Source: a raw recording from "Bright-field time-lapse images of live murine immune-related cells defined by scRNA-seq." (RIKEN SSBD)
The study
Single live mouse cells were filmed in bright field, then isolated by an automated cell picker and profiled by single-cell RNA sequencing, which gave each cell its type. One set covers three cell lines (T cell, leukemia, hematopoietic progenitor); the other covers primary peripheral blood mononuclear cells (CD4+ T, CD8+ T and B cells).

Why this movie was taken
It is one of many single-cell recordings pairing live appearance with a sequencing-defined type. This cell was typed as a primary blood B cell. No treatment, stimulus or control is recorded; medium, temperature and substrate are unknown. Imaging was greyscale transmitted light, one focal plane, 20x objective, inverted Nikon Ti2-E. There is no fluorescent marker; brightness is optical contrast and depends on focus. There are 30 frames, 1 min apart, 0 to 29 min, none dropped or averaged. The single panel is a 32 x 32 µm crop, enlarged 4x to 400 x 400 px (0.08 µm per pixel) with fixed contrast. The crop appears re-centred on the cell in each frame (inferred), so travel cannot be judged. Any other cell in view is of unknown type.

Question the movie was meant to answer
What do this cell's outline, size, internal texture and optical contrast look like over 29 min, and do they change?

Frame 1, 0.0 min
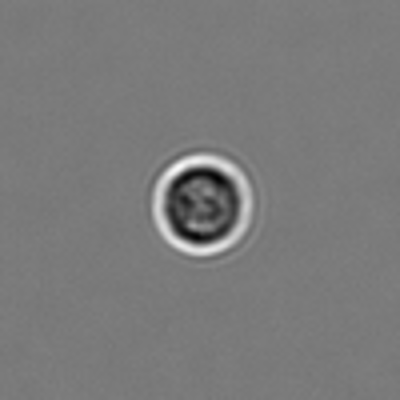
This is a single mouse B cell from blood, a type assigned afterwards from its RNA. Resting B cells in general are small and quiescent: a nucleus of largely condensed chromatin nearly fills the cell, with a thin rim of cytoplasm holding a few mitochondria and ribosomes. Beneath the membrane, a cortex of actin and myosin, tied to the membrane by ERM proteins, keeps the surface under tension, while ion pumps hold volume steady. In the body such cells circulate rounded and, on meeting adhesive ligands, chemokine or antigen, can polarise, crawl or spread. No stimulus is recorded here, so the movie asks what the unprompted cell looks like and whether it stays that way over 29 min.

At the start the cell is rounded and unpolarised, roughly 6–7 µm across, the size expected of a resting lymphocyte. Its smooth, nearly circular edge shows no lamellipodium, uropod or bleb, suggesting even cortical tension and little adhesion. The sharp, continuous rim fits an intact, refractile cell, though one frame cannot prove viability. The mottled interior probably combines clumped chromatin with overlying organelles, but defocus also shapes this pattern, so no single patch can be named. No neighbour touches the cell.

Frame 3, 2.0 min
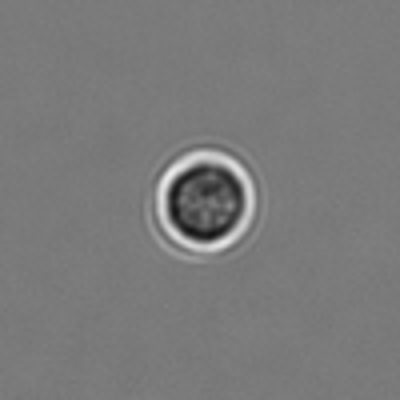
The B cell holds its resting, rounded form: its diameter is unchanged, so volume regulation and cortical tension appear steady, and it does not visibly spread. By 2 min the edge has a shallow shoulder on one side. That could be a small, local imbalance in the actomyosin cortex or a slightly non-spherical cell seen from a new angle, and a single frame cannot separate these.

A faint arc also follows about a quarter to a third of the circumference at 2 min. It is about three times brighter than the even diffraction fringe elsewhere, so it is more than that fringe. It has about the curvature of the cell itself, and the whole rim is some 15–20% fainter than a second image of the cell displaced by about 1.2 µm would leave it without, so slight movement during the exposure explains it more simply than a lamellipodium.

The interior changes more: its light and dark patches are rearranged at 1 min and again at 2 min, with no patch traceable between frames. In other interphase cells, chromatin shifts only fractions of a micrometre per minute, so wholesale chromatin remodelling is unlikely. More probably the loosely attached cell turns or rocks, with organelle movement contributing, while blur softens the texture at 2 min.

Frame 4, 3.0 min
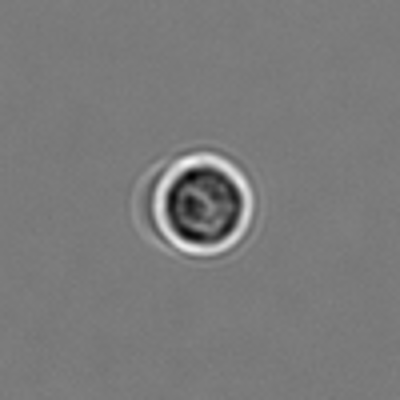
The B cell probably stays a quiet, rounded cell, although a smooth, faint crescent now stands about 1.7 µm beyond the rim on one side and joins it at both ends. Taken alone, it could be a shallow bleb, where membrane lifts off the cortex and internal pressure fills it, or a small actin-driven lamellipodium. Its form argues against both: the arc has nearly the cell's own radius, a dark band lies just inside it as it does inside the true rim, and the whole rim is about 15% fainter, which matches the brightness of the crescent. A second, faint image of the cell displaced by about 2 µm would produce all three, so brief movement during the exposure is the simpler reading. A thin protrusion cannot be excluded.

The arc seen at 2 min has the same character and lies about an eighth of the circumference away, so it needs no separate biological cause.

The body keeps its diameter, so the cell is neither spreading nor swelling. Its interior is rearranged again, consistent with turning of a loosely attached cell.

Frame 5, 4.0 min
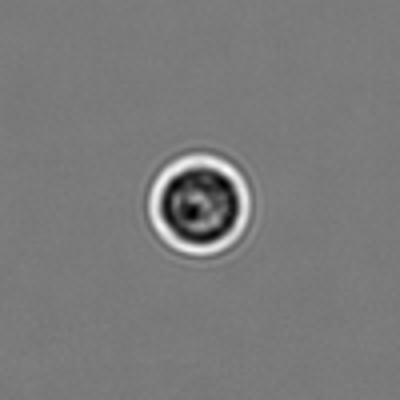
The B cell is round, with no protrusion, and probably turns as a unit. The crescent seen at 3 min is gone, leaving only an even diffraction fringe, and the whole rim is brighter again by about 15%. That joint recovery fits a sharp, single exposure of an unchanged cell better than a bleb being pulled back, which in other cells takes one to two minutes (PMC4632591) and need not alter the rim on the far side.

Inside, a dark patch and the pale curved band beside it reappear about 25° farther around the cell, and the texture near the edge shifts by nearly the same angle. If these are the same structures, nucleus and peripheral cytoplasm moved together, as in passive turning of a loosely attached cell. The patch is darker and more compact, which could be the sharper image or a slight tilt, so it need not mean that chromatin condensed.

The body's diameter is unchanged, and there is no lasting spreading, polarity or swelling.

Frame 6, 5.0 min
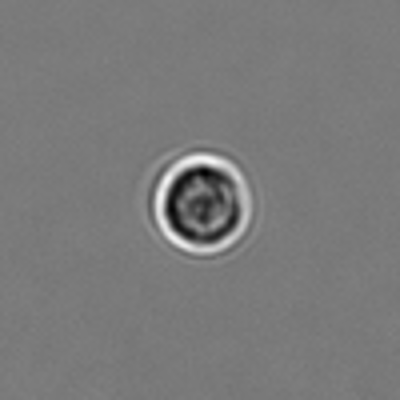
The B cell stays round and keeps roughly its size, but one flank is now uneven. Along about a quarter of the circumference the bright rim dims and flattens, and the dark band inside it thins and breaks. Because the change is strongest on one side, a whole-cell focus shift cannot fully explain it. The cortex may be locally slackening or rearranging there, which in other cells can precede a bleb, or a small bulge may be forming above or below the focal plane. A slight tilt of a non-spherical cell would look similar.

On the opposite side a faint arc again stands outside the rim, and the rim as a whole is fainter, as at 2 and 3 min. Movement during the exposure probably produces this arc and may exaggerate the uneven flank, so neither is good evidence of a protrusion.

The compact dark patch and its curved pale neighbour are no longer recognisable, replaced by a diffuse central dark area. The coherent turn seen a minute ago therefore cannot be followed further; tilt, organelle movement or blur probably contributes.

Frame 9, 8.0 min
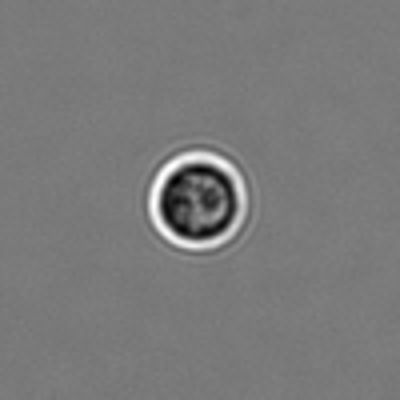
The B cell stays round and resting, and by 7 and 8 min its edge is even. At 6 min a very faint crescent stands about 2 µm beyond the rim on one flank, about twice as far out as the diffraction fringe elsewhere; by 7 min it is gone. It lies on the same side as the arcs at 3 and 5 min, and the rim is slightly fainter while it is present, so a displaced second image of a cell that moved during the exposure explains it more simply than a second bleb or lamellipodium. A thin protrusion remains possible.

The flank that was uneven at 5 min has largely evened out by 6 min without bulging. The body keeps its diameter, so nothing here leads to spreading or polarity.

A pale zone along one side of the interior stays in a similar place from 6 to 8 min, while the dark patches beside it rearrange and sharpen into two. If it is one structure, the cell turned less than about 10° per minute, and organelle movement or focus contributes more to the change.

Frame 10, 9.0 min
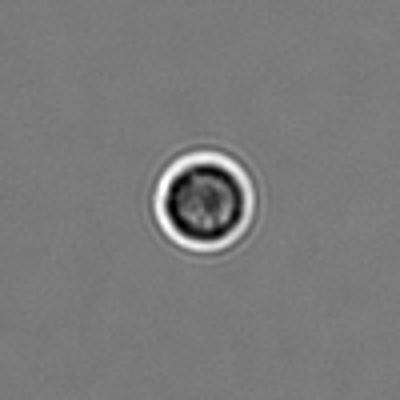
The B cell stays in its rounded, resting state: its diameter is unchanged, no protrusion appears, and the outline has now been even for three frames in a row. The cortex therefore seems to hold even tension, with no progress toward spreading or crawling. A very slight corner on one flank is too small to call a bleb.

Inside, one of the two dark patches has nearly faded, while the other is blurrier and about half a micrometre closer to the centre. A pale curved band beside it and a small pale spot near the edge keep roughly their places. If these are the same structures, the cell turned only slightly, and the fading is more likely a small tilt, organelle drift or focus shift than chromatin reorganising. This supports the limited turning inferred from 6 to 8 min.

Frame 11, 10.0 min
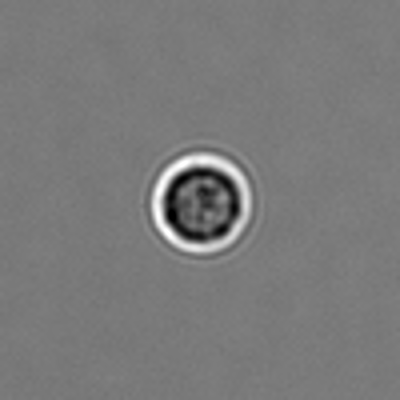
The B cell stays round with its diameter unchanged and no protrusion beyond the rim, so volume and overall cortical tension still hold. Its edge is slightly less even than a minute ago: on one flank the dark band just inside the rim is shallowly notched, and the outline flattens over a short arc. This could be a small local imbalance in actomyosin tension, but a slight tilt of a not-quite-spherical cell would look the same. The similar uneven flank at 5 min evened out without bulging, so it need not herald a bleb.

Inside, the blurred central dark patch gives way to a sharper, lobed one nearer the edge, and the pale band and pale spot no longer keep their shapes or places. The cell probably tilted or rolled, with organelle movement and focus contributing, so the limited turning I inferred from 6 to 9 min does not clearly continue. Large-scale chromatin rearrangement remains unlikely within a minute.

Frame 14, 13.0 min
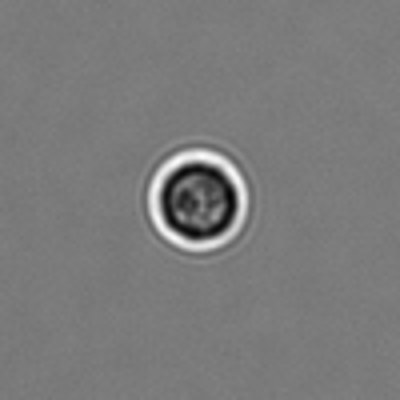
The B cell goes through a brief local disturbance at its edge and recovers. The flank that was notched at 10 min becomes more uneven by 11 min: its bright rim dims and the dark band inside thins and partly breaks, much as at 5 min. By 12 min the band has re-formed, leaving a slight corner, and at 13 min the outline is nearly even. A passing slackening of the actomyosin cortex, or a small bulge above or below focus, could explain this; tilt of a non-spherical cell could too. No clear protrusion extends beyond the rim, and the unchanged diameter argues against swelling or spreading.

Inside, two dark patches on opposite sides of the centre at 11 min remain recognisable and in place but paler at 12 min. By 13 min the larger appears about 1 µm, or some 60°, farther around the interior, with the other fainter. If these are the same structures, the central part of the cell turned; the texture near the edge does not follow clearly, so organelle movement, tilt or focus probably contributes too.

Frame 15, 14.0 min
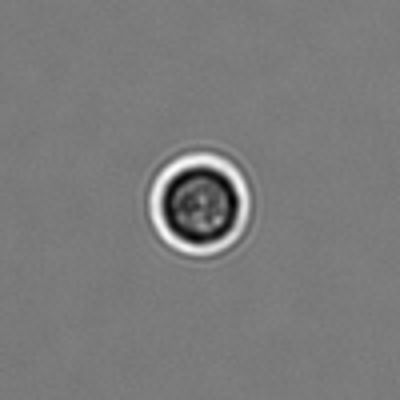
The B cell is in a quiet minute: it stays round at the same diameter, no protrusion extends beyond the rim, and the dark band inside the edge is now continuous and nearly even all round. The cortex has therefore probably finished recovering from the disturbance around 11 min and holds fairly uniform tension again, with no drift toward spreading, polarity or swelling.

The interior is unusually well preserved. The larger dark patch stays on the same side of the centre, though paler, and the pale spot in the middle and the pale area near one edge keep their places, the latter tightening into a compact bright spot. If these are the same structures, the cell barely turned, and small organelle movements or a slight focus change are enough to explain the differences. Chromatin that stays largely in place would also fit this. The calm edge and the stable interior coincide here, but one minute cannot show that they are linked.

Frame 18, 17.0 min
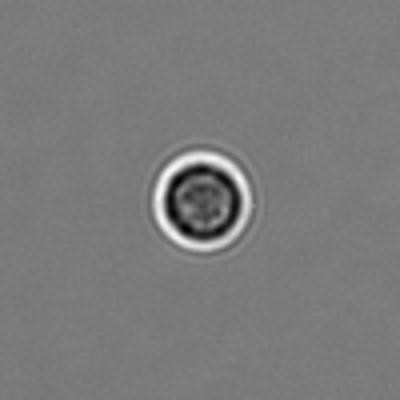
The B cell keeps its resting form, with a steady diameter and no protrusion beyond the rim, while its contents turn together. Between 14 and 15 min the dark patch and the pale spots all reappear farther around in the same direction, and the texture of the core and of the cytoplasm near the edge shifts by the same angle, about 40°. If these are the same structures, nucleus and cytoplasm moved as one body, as in passive turning of a loosely attached cell, and the chromatin pattern itself changed little.

By 16 min the pattern is no longer recognisable, and by 17 min it is a diffuse dark centre with a paler border, so tilt, organelle movement or focus probably adds to any further turning.

The edge becomes faintly angular at 15 and 16 min and is smoother again by 17 min, apart from a slight unevenness on one flank; small tension differences or tilt could explain this. The interior thus moves while the edge stays fairly calm, which weakens the link I raised at 14 min.

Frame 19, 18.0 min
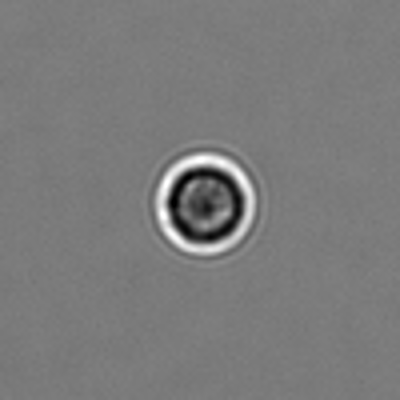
The B cell stays in its resting state: it remains round at the same diameter and extends no protrusion, so volume control and overall cortical tension hold for another minute. The flank that was slightly uneven at 17 min is smoother, while the dark band just inside the rim is now a little thicker at a neighbouring point. A change this small could be a minor shift in cortical tension or a slight tilt, and does not count as a new disturbance.

Inside, the diffuse dark centre gathers into a compact dark patch close to the middle, while the pale border on one side stays roughly in place as a curved band. If that band is the same structure, the cell turned little, and organelle drift or a small focus change probably sharpened the patch. Chromatin condensing within a minute is unlikely, since similar patches have come and gone throughout.

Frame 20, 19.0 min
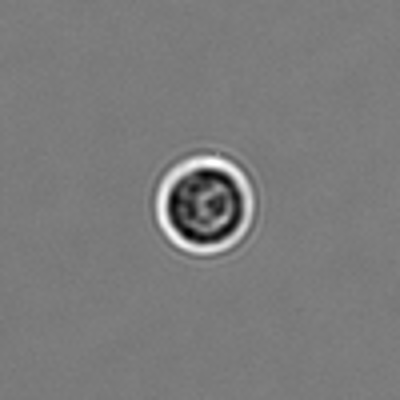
The B cell stays round and unspread for another minute, so its cortex still contains the cell under fairly even tension. Its apparent diameter is at most about 3% smaller, too little to separate from a focus change and not evidence of shrinkage. Along one flank the dark band inside the rim thins and greys, but the outer edge stays smooth, so a slight tilt or organelles lying close beneath the membrane explain this as well as a slack cortex. A tiny speck just outside the rim could be a fine surface projection or debris; one frame cannot tell.

Inside, the single central dark patch gives way to several patches separated by a branching pale zone, while the pale curved band near the edge keeps its place and sharpens. If that band is the same structure, whole-cell rolling is unlikely; organelle movement, a small tilt or a different focal level through clumped chromatin fits better. The quick loss of the central patch further argues against chromatin having condensed there.

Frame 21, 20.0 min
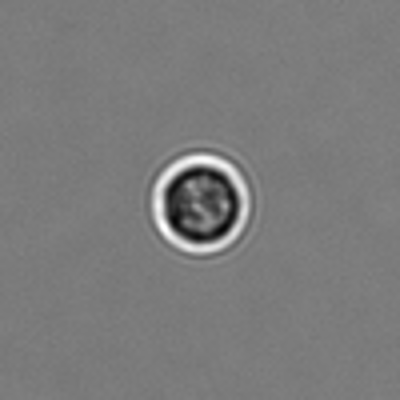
The B cell probably turns by roughly 40° within this minute while staying round at the same diameter and extending no protrusion. The pale band near the edge, now shortened, and the dark patches around the centre appear shifted around the cell in the same direction. If these are the same structures, nucleus and cytoplasm moved largely together. Passive turning of a loosely attached cell explains this more simply than chromatin rearrangement. The pattern as a whole matches only loosely, and the softer contrast suggests some focus change or tilt as well, so confidence is moderate at best.

The thinned dark band on one flank appears to move with the interior and now forms a flatter, greyer arc, while its former site has filled in. This suggests a local irregularity carried with the cell, such as organelles beneath the membrane or a persistent cortical difference, rather than repair and fresh slackening. The speck beside the rim is gone, so its nature stays unresolved.

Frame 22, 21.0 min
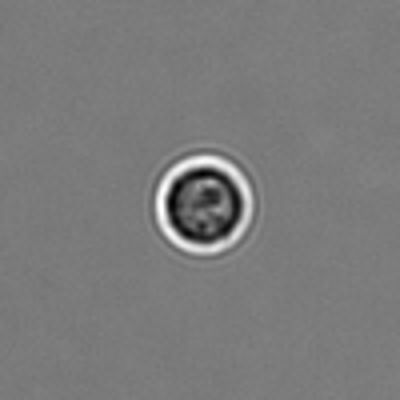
The B cell stays round at essentially the same diameter, so volume control and overall cortical tension hold, but its edge develops a small local kink. On one flank the bright rim narrows and steps inward by only a few tenths of a micrometre, close to the resolution limit. A slight cortical indentation, a tiny surface fold or a small bulge beside the kink could produce this. It is not a clear protrusion.

The flattened, greyer arc from 20 min, roughly opposite the kink, has filled in and does not reappear clearly elsewhere. This weakens my suggestion that a persistent irregularity was being carried around with the cell.

Inside, one dark patch deepens and gains lobes at nearly the same place, while the pale areas shift and a small dark spot appears near the edge. No single in-plane rotation accounts for all of this, so the turn inferred at 20 min does not clearly continue. Tilt, organelle movement or a change in focal level probably contributes.

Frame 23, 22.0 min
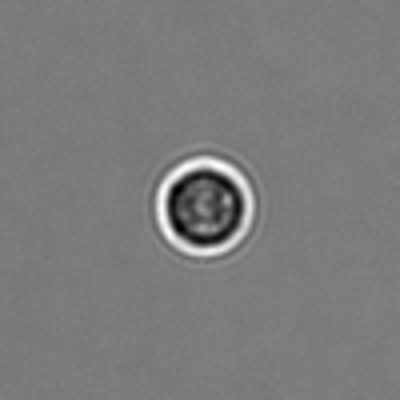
The B cell smooths out its edge kink within a minute and stays round at the same diameter, with no protrusion beyond the rim. The kink at 21 min was therefore transient and did not lead to a bleb. A small cortical indentation or fold could have relaxed under actomyosin tension, or a slight tilt could have taken it out of the focal plane. The rim is now faintly angular at another point, and the dark band inside it is thicker at two places on one side. These differences match the minor fluctuations seen throughout and do not indicate polarisation.

Inside, the lobed dark patch breaks up, leaving a paler centre flanked by weaker dark areas, with a compact pale spot near the edge. That spot could be the earlier pale area carried around by a turn, but the dark patch does not keep its shape, so in-plane turning alone is insufficient. Tilt, organelle movement or a focus change probably contributes, and wholesale chromatin reorganisation remains unlikely.

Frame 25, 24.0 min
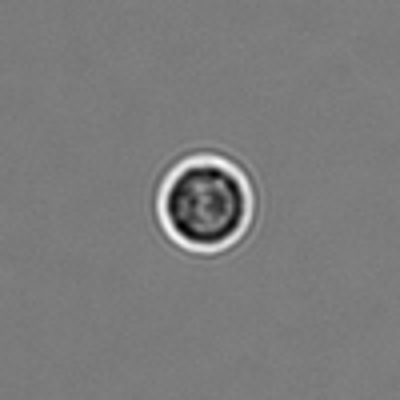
The B cell keeps its round, unspread form, and its contents may be turning slowly. The compact pale spot seen at 22 min appears about 20° farther around the interior at 23 min and nearly as much again, in the same direction, by 24 min, where it cuts slightly into the dark band inside the rim. If it is one structure, it travelled roughly 1.2 µm in two minutes. The rest of the interior also matches best after shifts of about 17° and 20° in that direction, though only loosely, because the dark patches change shape and blur. Slow turning of the whole loosely attached cell would therefore carry the spot at the right pace. Movement of an organelle or vesicle in the cytoplasmic rim remains possible, as do tilt and focus.

The outer edge remains smooth where the inner band is notched. This suggests a structure close beneath the membrane rather than a slack cortex, and the nearly unchanged diameter argues against swelling or spreading.

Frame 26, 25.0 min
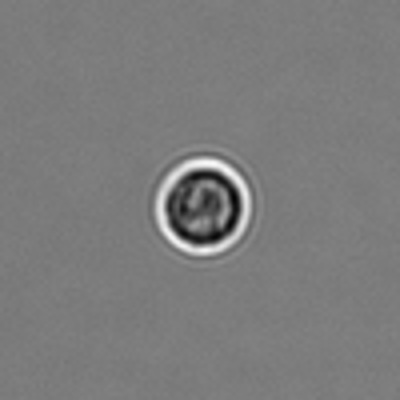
The B cell stays round with no protrusion, so overall cortical tension still holds. Its rim diameter, about 6.9 µm, is within 1% of a minute ago and some 3% below that at 13–14 min, too little to separate from focus. The small structure I followed from 22 to 24 min can no longer be traced. The pale spot is gone from its place at the edge, and the dark band it notched is continuous again. A pale spot now ends a curved band about a quarter of the circumference away, but reaching it would take over 3 µm in one minute, several times the earlier pace, so it is probably a different structure. Neither slow turning nor a travelling organelle can therefore be followed further; the spot may have left the focal plane.

The main dark patch stays just off centre, while a smaller one opposite appears about 0.7 µm closer to the edge and a broad pale area forms along another flank. If these are the same structures, rigid in-plane turning does not explain the change; tilt, organelle movement or focus probably does. The inner dark band is greyer on one side, but the outer edge there stays smooth, giving no sign of a bleb.

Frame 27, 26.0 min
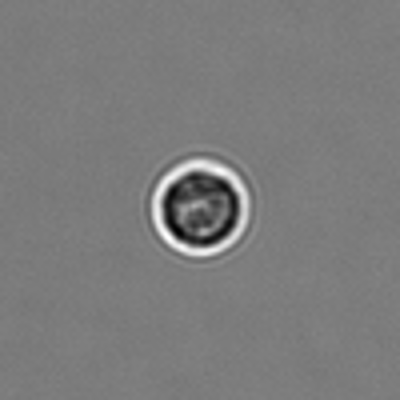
The B cell probably turns by about 60–80° within this minute while staying round at the same diameter. The greyer stretch of the inner dark band, the dark strip beside it, the pale zone separating that strip from the main dark patch, and the broad pale area along another flank all reappear farther around in the same direction. If these are the same structures, nucleus and cytoplasm moved together, as in passive turning of a loosely attached cell. The main patch's slightly different angle and shape suggest some tilt or organelle movement too. This weakens my argument at 25 min that the edge spot moved too fast to be the same structure, since turning can carry structures that far.

The edge has a shallow corner beside the greyer stretch, but no bulge extends beyond the rim. Organelles beneath the membrane or a slightly slack cortex could explain this; neither spreading nor swelling is visible.

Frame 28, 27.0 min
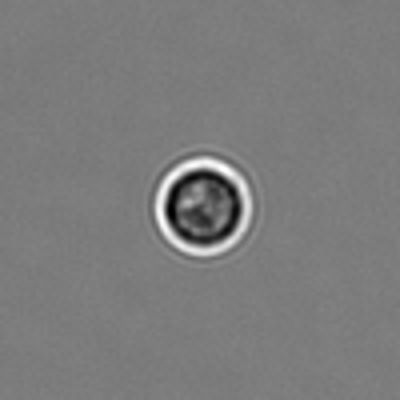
The B cell stays round at nearly the same diameter and evens out its edge, so volume control and overall cortical tension still hold. The shallow corner seen at 26 min has relaxed, and the greyer stretch of the inner dark band beside it is dark and continuous again, with no protrusion beyond the rim. It was therefore another transient irregularity, not the start of a bleb.

Inside, the dark strip beside that stretch also disappears, and pale spots occupy its side of the cell. The main dark patch barely moves, while the smaller one shifts by roughly 0.6 µm. If these are the same structures, the in-plane turn inferred at 26 min did not continue as a rigid rotation. A tilt that carried peripheral organelles out of focus could explain both the lost strip and the smoother edge; organelle movement plus independent cortical recovery could look the same. Wholesale chromatin rearrangement remains unlikely.

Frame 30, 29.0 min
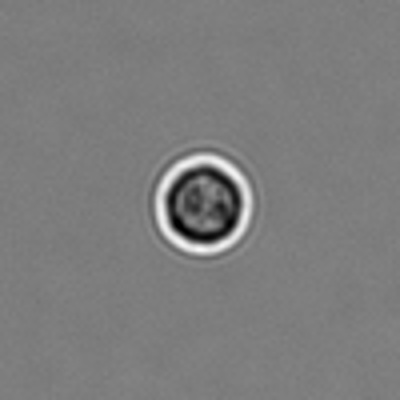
The B cell ends the recording in its resting, rounded form, with no protrusion, and may still be turning. Two dark patches on opposite sides of the centre reappear about 60–80° farther around at 28 min, then roughly 25–45° farther in the same direction at 29 min, opposite to the turn at 26 min. If they are the same structures, nucleus and cytoplasm turn together, but the whole pattern matches only loosely; the unequal angles and changing texture suggest added tilt, organelle movement or focus change.

The edge is disturbed briefly again: at 28 min one flank's rim dims and its inner dark band thins, and by 29 min the band is continuous but the outline is slightly angular and about 3–4% longer along one axis. Earlier frames show as much elongation, so uneven cortical tension, a non-spherical cell turning or ordinary variation could explain it; it is no sign of polarisation.

Over 29 min, then, the cell holds its size and shows no protrusion that can be trusted, since the crescents at 2–6 min are probably a displaced second image. Its changing interior more likely reflects turning, organelle movement and focus than activation or chromatin remodelling.

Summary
This mouse blood B cell behaves like a resting lymphocyte. In such cells an actomyosin cortex, tied to the membrane, keeps the surface rounded, ion transport holds volume, and a nucleus of largely condensed chromatin fills most of the interior. From 0 to 29 min the cell stays round, about 6–7 µm across, without spreading or lasting polarity.

Faint crescents outside the rim at 2, 3, 5 and 6 min look like small blebs or lamellipodia but probably are not. They lie on one side, have about the cell's own curvature, and appear while the whole rim is 7–18% fainter, as a second faint image displaced by 1–2 µm would produce. Real edge changes are slight and short-lived (5, 10–12, 21, 26 and 28 min), each largely smoothed within one or two minutes. Cortical tension probably restores the outline, though tilt could look similar.

The interior pattern changes repeatedly. Between 3 and 4 min it shifts by about 25°, and between 14 and 15 min by about 40°, in core and periphery alike, so nucleus and cytoplasm sometimes turn together. It barely turns from 7 to 9 and from 13 to 14 min. At other times, tilt, organelle movement or focus must contribute.

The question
The movie answers this partly. The outline and size are clear: the cell is nearly circular throughout, its longest and shortest diameters differing by only about 2–5%. Its rim diameter stays between 6.9 and 7.2 µm, about 3% smaller at 19 and 24–26 min than at 13–14 min, which focus could explain. No protrusion is established. Optical contrast is lower at 0–3 and 5 min, probably from movement during the exposure, and from 7 min stays high, with a bright rim and dark inner band; local dimming recovers.

Internal texture clearly changes, from mottled at 0 min to two dark patches at 8 min, diffuse at 17 min and two patches again at 29 min. Turning explains some steps; the rest stays unresolved, because one unlabelled plane cannot separate tilt, organelle movement, focus and chromatin change.

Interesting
1. The interior sometimes turns as a unit, by about 25° by 4 min and 40° by 15 min, and probably by 60–80° in the opposite sense at 26 min. This could be passive rotation of a weakly attached cell, or the cell's contents turning inside a still surface. Confidence is high for the first two turns, moderate for 26 min, and low for those at 20 and 28–29 min and for mechanism. Track surface beads with labelled DNA, on adhesive and non-adhesive substrates.

2. The crescents up to 6 min mimic protrusions. Confidence is moderate that they are a displaced image and low that any is a bleb. Film membrane and F-actin labels every few seconds with short exposures in 3D; a real bleb would carry labelled membrane and leave the far rim unchanged.

3. One flank's rim dims and its inner band thins at 5, 11 and 28 min, on roughly the same side of the image although the contents turn in between. This could be a cortical weakness or attachment that does not turn with the contents, or uneven illumination revealing tilt. Confidence is low. Image the cortex with labelled myosin II and rotate the dish relative to the lamp.

